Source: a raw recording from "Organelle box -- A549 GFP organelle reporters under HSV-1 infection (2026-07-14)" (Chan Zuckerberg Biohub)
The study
Live A549 human lung adenocarcinoma cells, each well carrying one GFP-tagged organelle marker, were left uninfected or infected with mCherry-tagged herpes simplex virus 1 (HSV-1) at MOI 3 and imaged on a spinning-disk confocal.

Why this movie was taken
It is one field of many (32 infected, 18 uninfected with this marker), collected to record organelle reporters with and without infection; it was not chosen for what it shows. This is infected well D2. Top left: GFP, labelled EDC4 (P-bodies), but the name is doubtful; the pattern matches ATG101 (autophagosome formation sites) on other plates, so lines may have been swapped. Top right: label-free phase, one plane. Bottom left: viral mCherry, which fills infected cells, one plane. Bottom right: Hoechst (DNA), one plane. Six frames at 0, 3, 6, 9, 12 and 15 h after virus was added; 0.351 µm per pixel. GFP is a maximum projection that may miss part of the cells' depth. Fluorescence has fixed contrast, gamma 0.7, and may saturate; bleaching, drift and focus are uncorrected. Cells can move, divide or detach unseen between frames.

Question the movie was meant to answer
Do the GFP pattern, viral signal, nuclei and cell shape change over 15 h after virus addition, and if so, when and in which cells?

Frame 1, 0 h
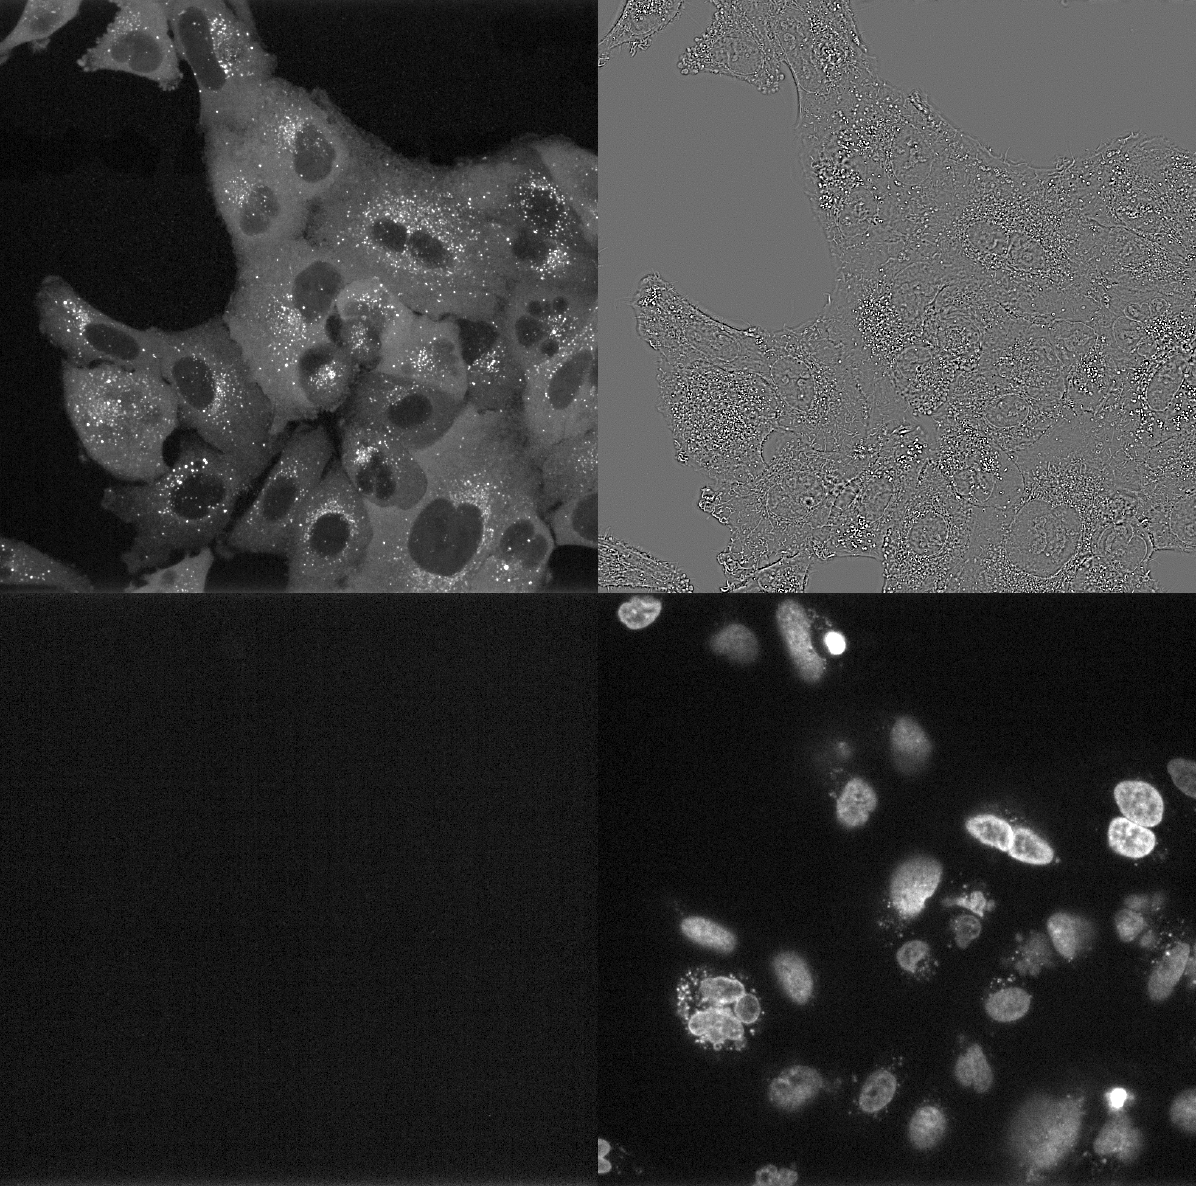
These A549 lung epithelial cells form a flat, adherent island with free edges, and each carries a GFP reporter whose identity is uncertain. EDC4 would mark P-bodies, where it scaffolds mRNA decapping; ATG101 belongs to the ULK1 complex that starts autophagosome formation. The protein is spread through the cytoplasm, largely excluded from nuclei, and concentrated in many puncta, often crowded beside the nucleus. Dozens of small foci in many cells seem more than P-bodies usually give, but that does not settle it.

Either system could meet HSV-1. In other work, the virus delivers its genome to the nucleus, where replication compartments displace chromatin; its vhs protein degrades mRNA, and ICP34.5 binds Beclin 1 to restrain autophagy.

At virus addition, no cell shows mCherry above background, as expected before viral gene expression, so this is the baseline. The cells are spread and touching, with mostly smooth, oval nuclei. The population is already uneven: some cells have paired nuclei, one has a giant nucleus, and one has several nuclear bodies surrounded by Hoechst-positive specks, perhaps micronuclei or dye in lysosomes. Two compact, intensely stained bodies are probably dying cells or their remains. None of these features can be credited to infection.

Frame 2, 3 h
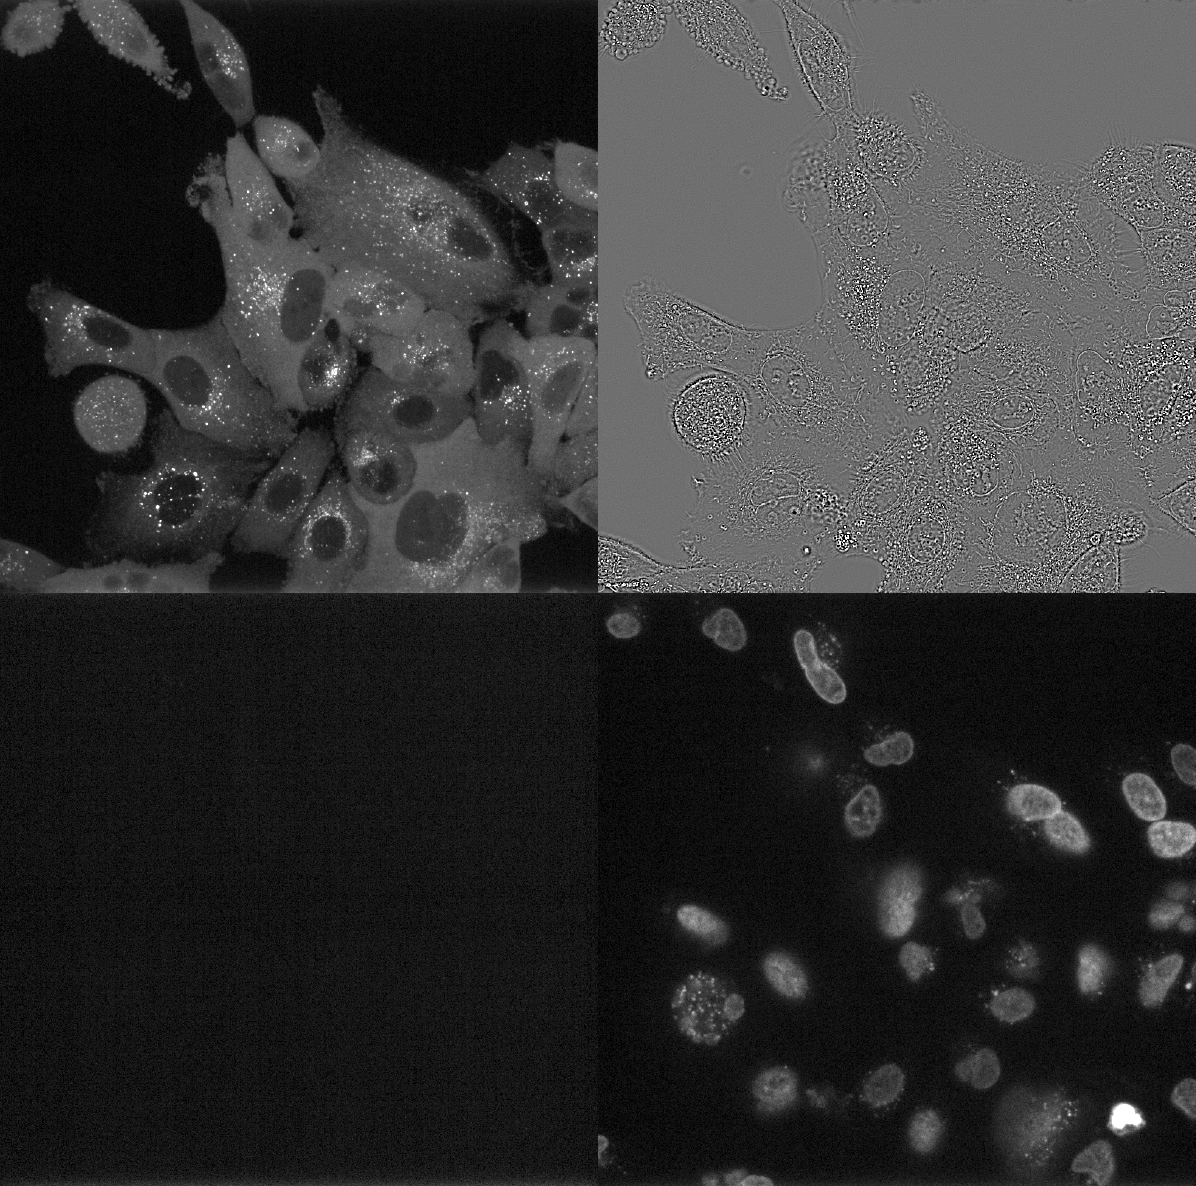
The cells have begun to pull in, and the first signs of nuclear remodelling precede any viral mCherry. In the nucleus of a cell near the island's top, evenly filled at 0 h, Hoechst-stained DNA now leaves dark cavities crossed by bright specks and edged by a rim. Its elongated neighbour has one small round cavity at the tip of its nucleus. Neither has mCherry above background. Early replication compartments would look like this, and in other work compartments coalesce and displace chromatin from about 4 h in Vero cells (PMC6832731), but single planes at two time points cannot exclude nucleoli or focus. Other nuclei stay filled.

The clearest shape change is in the multinucleated cell. It has rounded up, with fine fibres at its edge that are probably retraction fibres. Hoechst shows specks and one small nuclear body but no condensed chromosomes in this plane, so mitosis lacks support. Similar specks beside many intact nuclei favour dye-loaded vesicles, perhaps lysosomes, over micronuclei.

Along the island's upper edge, cells have narrowed or partly rounded and gaps have opened: cells cover about 59% of the field, down from 64%. Two uninfected fields spread further over the same interval, so ordinary A549 migration is a poor explanation and exposure to virus a better one. GFP puncta thin out somewhat, but they also do so without virus, and one cell now rings its nucleus with large foci.

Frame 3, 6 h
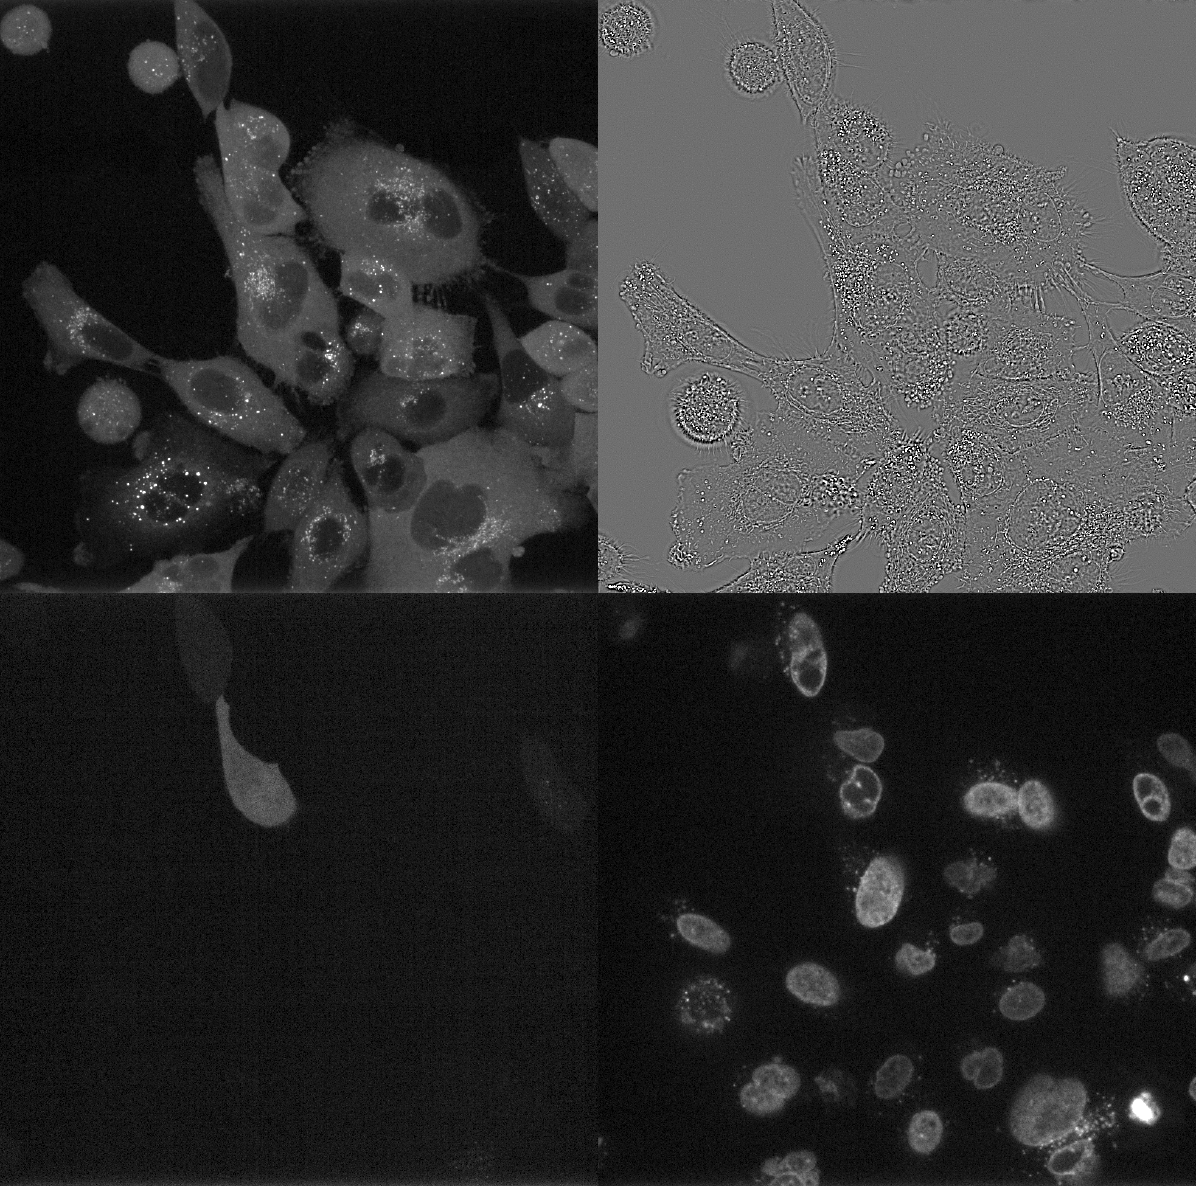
Viral gene expression has become detectable between 3 and 6 h, in only a few cells. One cell near the island's top fills with mCherry, its elongated neighbour and a cell at the far edge are fainter, and one at the lower edge is barely above background, its signal lying in specks over the nucleus. All four nuclei have Hoechst-poor cavities, with DNA pushed to the rim and into strands between them. In the first two, these enlarge hollows already present at 3 h. This matches HSV-1 replication compartments displacing host chromatin, and mCherry-negative nuclei mostly lack it. Uneven genome delivery or differing host states could explain the staggered onset; in other work onsets differed by more than 3 h even at MOI 5 (PMC5671993).

Cell retraction is much wider than the reporter. The large binucleate cell has contracted, leaving probable retraction fibres and gathering GFP puncta between its nuclei, yet it has no visible mCherry. A tailed cell has rounded up, though the single plane may miss signal in tall cells. Cells now cover about half the field, while two uninfected fields have kept spreading, so the retraction belongs to virus-exposed wells. It could reflect infection still below detection, incoming particles or signals from infected neighbours.

The elongated infected cell has fewer bright GFP puncta, but the other infected cells keep theirs, so no consistent viral effect is evident.

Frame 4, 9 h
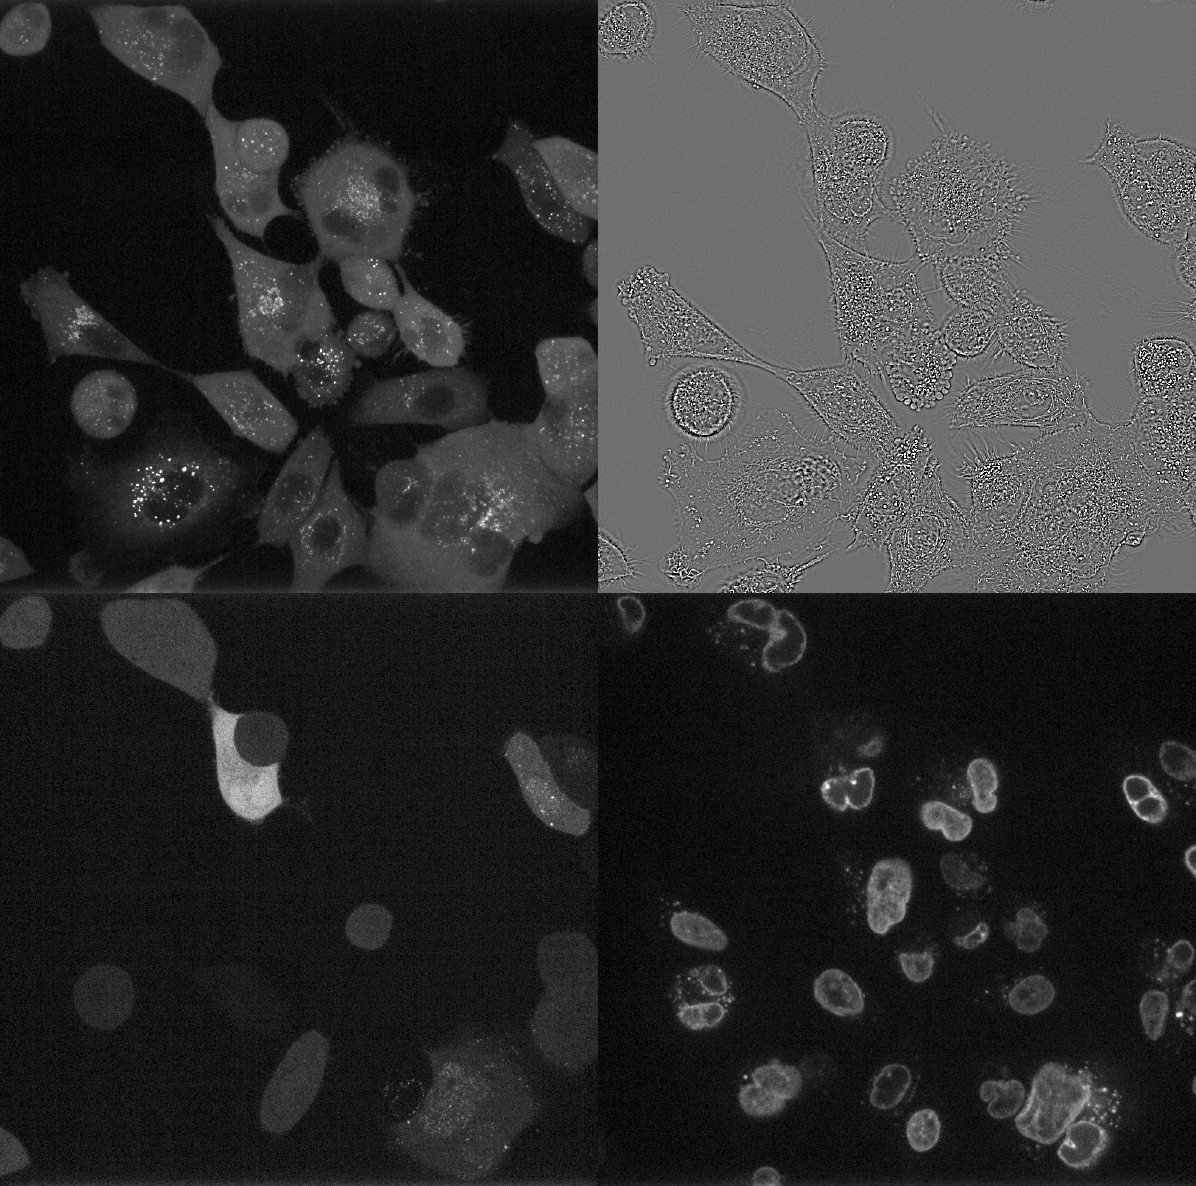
Viral expression now reaches far more of the island, with about fourteen cells mCherry-positive. The first strongly positive cell has brightened further, with somewhat more signal over its nucleus than in its cytoplasm, while late starters remain faint. Late detection alone cannot separate slow initial infection from cell-to-cell spread.

Chromatin changes again follow the reporter. The far-edge cell, the spindle-shaped lower cell and others have rimmed, Hoechst-poor nuclei, supporting expanding replication compartments. The rounded, speck-filled cell now has mCherry and hollow nuclear bodies, so its early rounding was probably infection-related. Yet the binucleate cell contracts further with solid nuclei and no detectable mCherry, so retraction alone does not identify infection.

The giant cell's nucleus, still filled at 6 h, is folded and rimmed, and granular mCherry within its outline is about twice as strong as in the cytoplasm. The hollow nucleus that first showed signal at the lower edge now lies in the same mCherry-filled cytoplasm, with no visible boundary; cell fusion could do this, though overlap could look the same. Beside it, a mostly dark cell carries a ring of mCherry specks along its nuclear outline, perhaps viral particles or early product. At the top, one broad positive cell occupies the place of two, but its two nuclear lobes match the elongated cell's already divided nucleus, so fusion there lacks support.

GFP puncta look smaller in some newly positive cells but remain clustered in the giant cell, so there is no uniform response.

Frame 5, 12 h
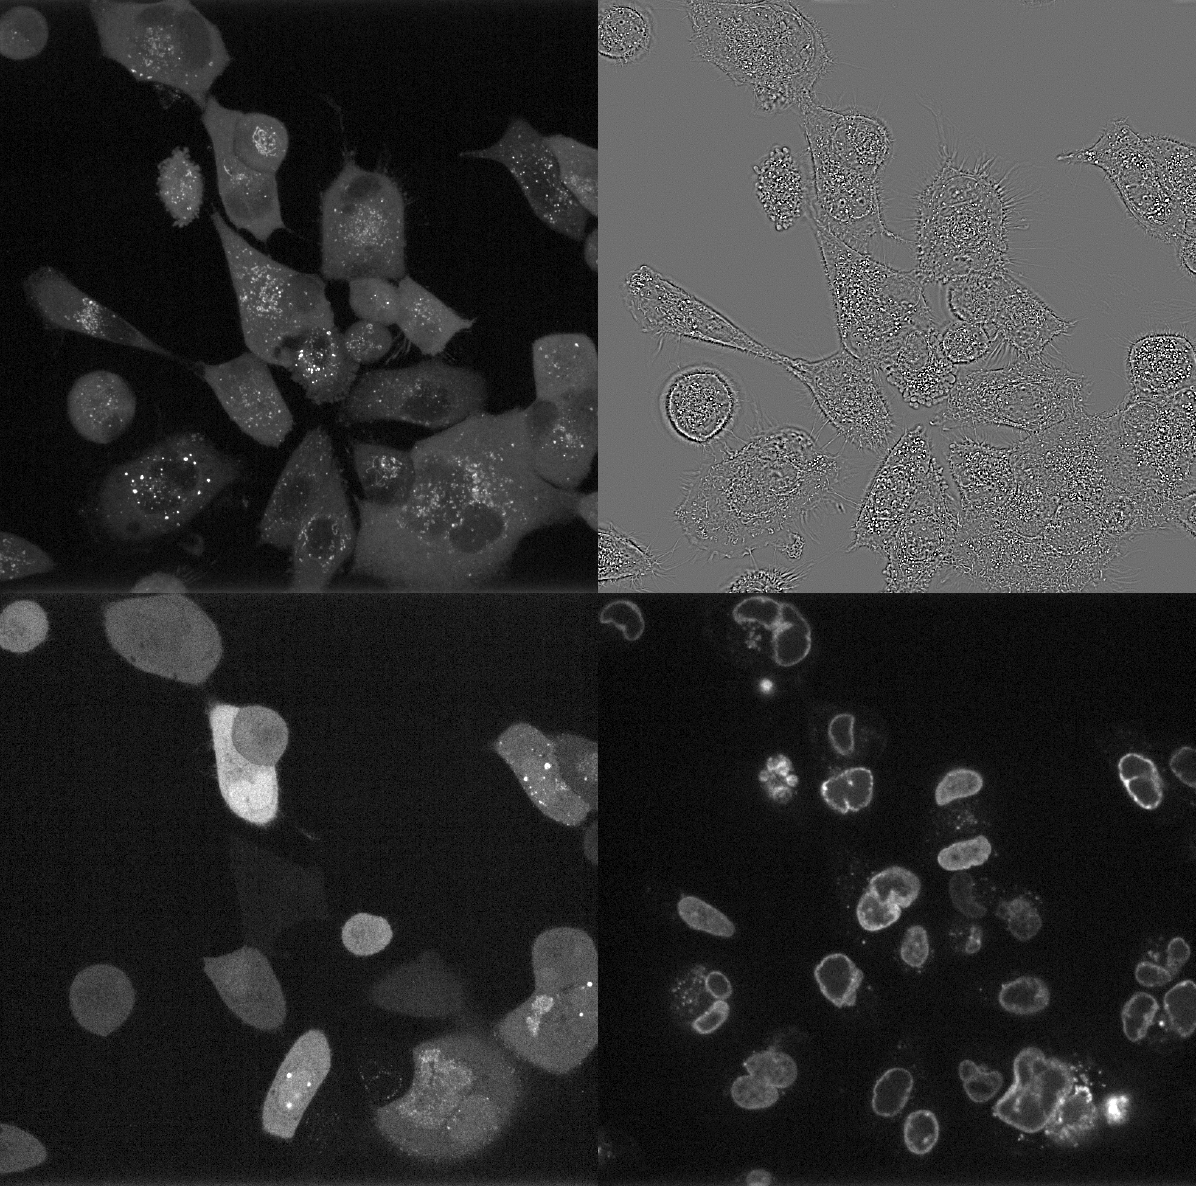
Late-starting cells are now entering detectable viral expression as earlier ones accumulate more product. The tapered central cell has gone from barely detectable to clear mCherry, while its triangular neighbour and an elongated cell are newly faint. In the tapered and triangular cells, nuclei that were mostly filled now have rims and cavities, and the elongated cell's nucleus has an off-centre hollow. Chromatin remodelling is therefore visible even where the reporter is weak, consistent with replication compartments expanding before much product builds up.

In the first strong cell, mCherry is now about 1.3 times stronger over the nucleus than in the cytoplasm, and bright patches overlap a nucleus in a right-edge cell. The giant cell's nuclear signal, already granular at 9 h, has intensified. Tagged product is probably gathering at sites of replication or assembly, though unequal cell thickness could contribute. The mostly dark cell beside the giant one keeps its ring of specks along the nuclear outline, and similar fine specks lie over the newly rimmed nucleus beside the spindle cell. Larger foci in other infected cells could be assemblies or degradative vesicles.

GFP puncta have dispersed in the triangular and giant cells, but the mCherry-negative cell with ringed foci also has fewer, so infection is not a sufficient explanation. The binucleate cell still has solid nuclei and no mCherry. A shrunken, blebbed body with clumped DNA, also mCherry-negative, is probably an apoptotic cell, and may have drifted in.

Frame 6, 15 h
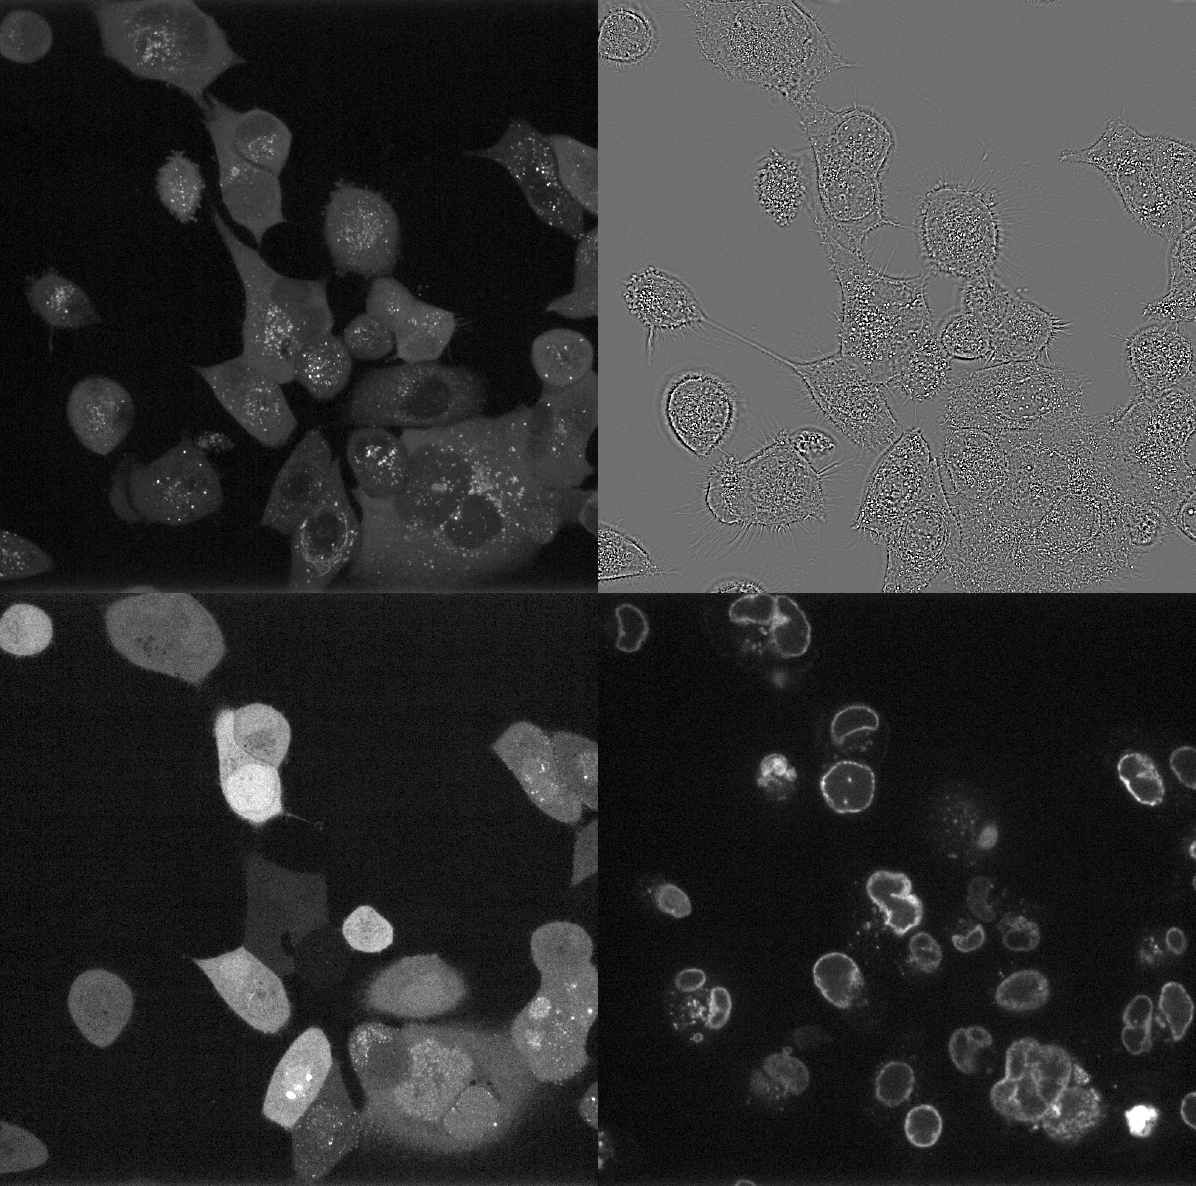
Most infected cells are progressing, with chromatin displacement in several running ahead of reporter buildup. The triangular cell is still faint in mCherry, yet its nucleus is now hollow, with DNA packed into a bright rim. Beside the spindle cell, the cell with GFP foci around its nucleus has only now become clearly mCherry-positive, although its nucleus was already rimmed at 12 h. The tapered and elongated cells have brightened sharply, and the cell that carried a ring of specks now has diffuse mCherry too.

In the first strong cell, the divided nucleus has become one round cavity, probably as replication compartments merged. mCherry fills that outline about 1.25 times more strongly than the cytoplasm, favouring nuclear accumulation. Its rounded neighbour shows the same preference within its crescent-shaped nucleus. The dim patch in that cell lies outside the nucleus, in the hollow of the crescent, where GFP foci cluster; the broad top cell has a similar dim patch among GFP foci and Hoechst specks. Crowded vesicles or other membranes there probably exclude the viral product.

The binucleate and left-hand tailed cells have retracted further without detectable mCherry, although the plane now barely cuts the binucleate cell's nuclei. Cells cover 39% of the field, while two uninfected fields are nearly full, so motility or imaging stress is a poor explanation for the population; undetected infection or effects of infected neighbours fit better. GFP foci are finer in a barely positive cell below the triangular one, but the giant cell keeps many large foci. The reporter therefore shows no uniform infection response by 15 h.

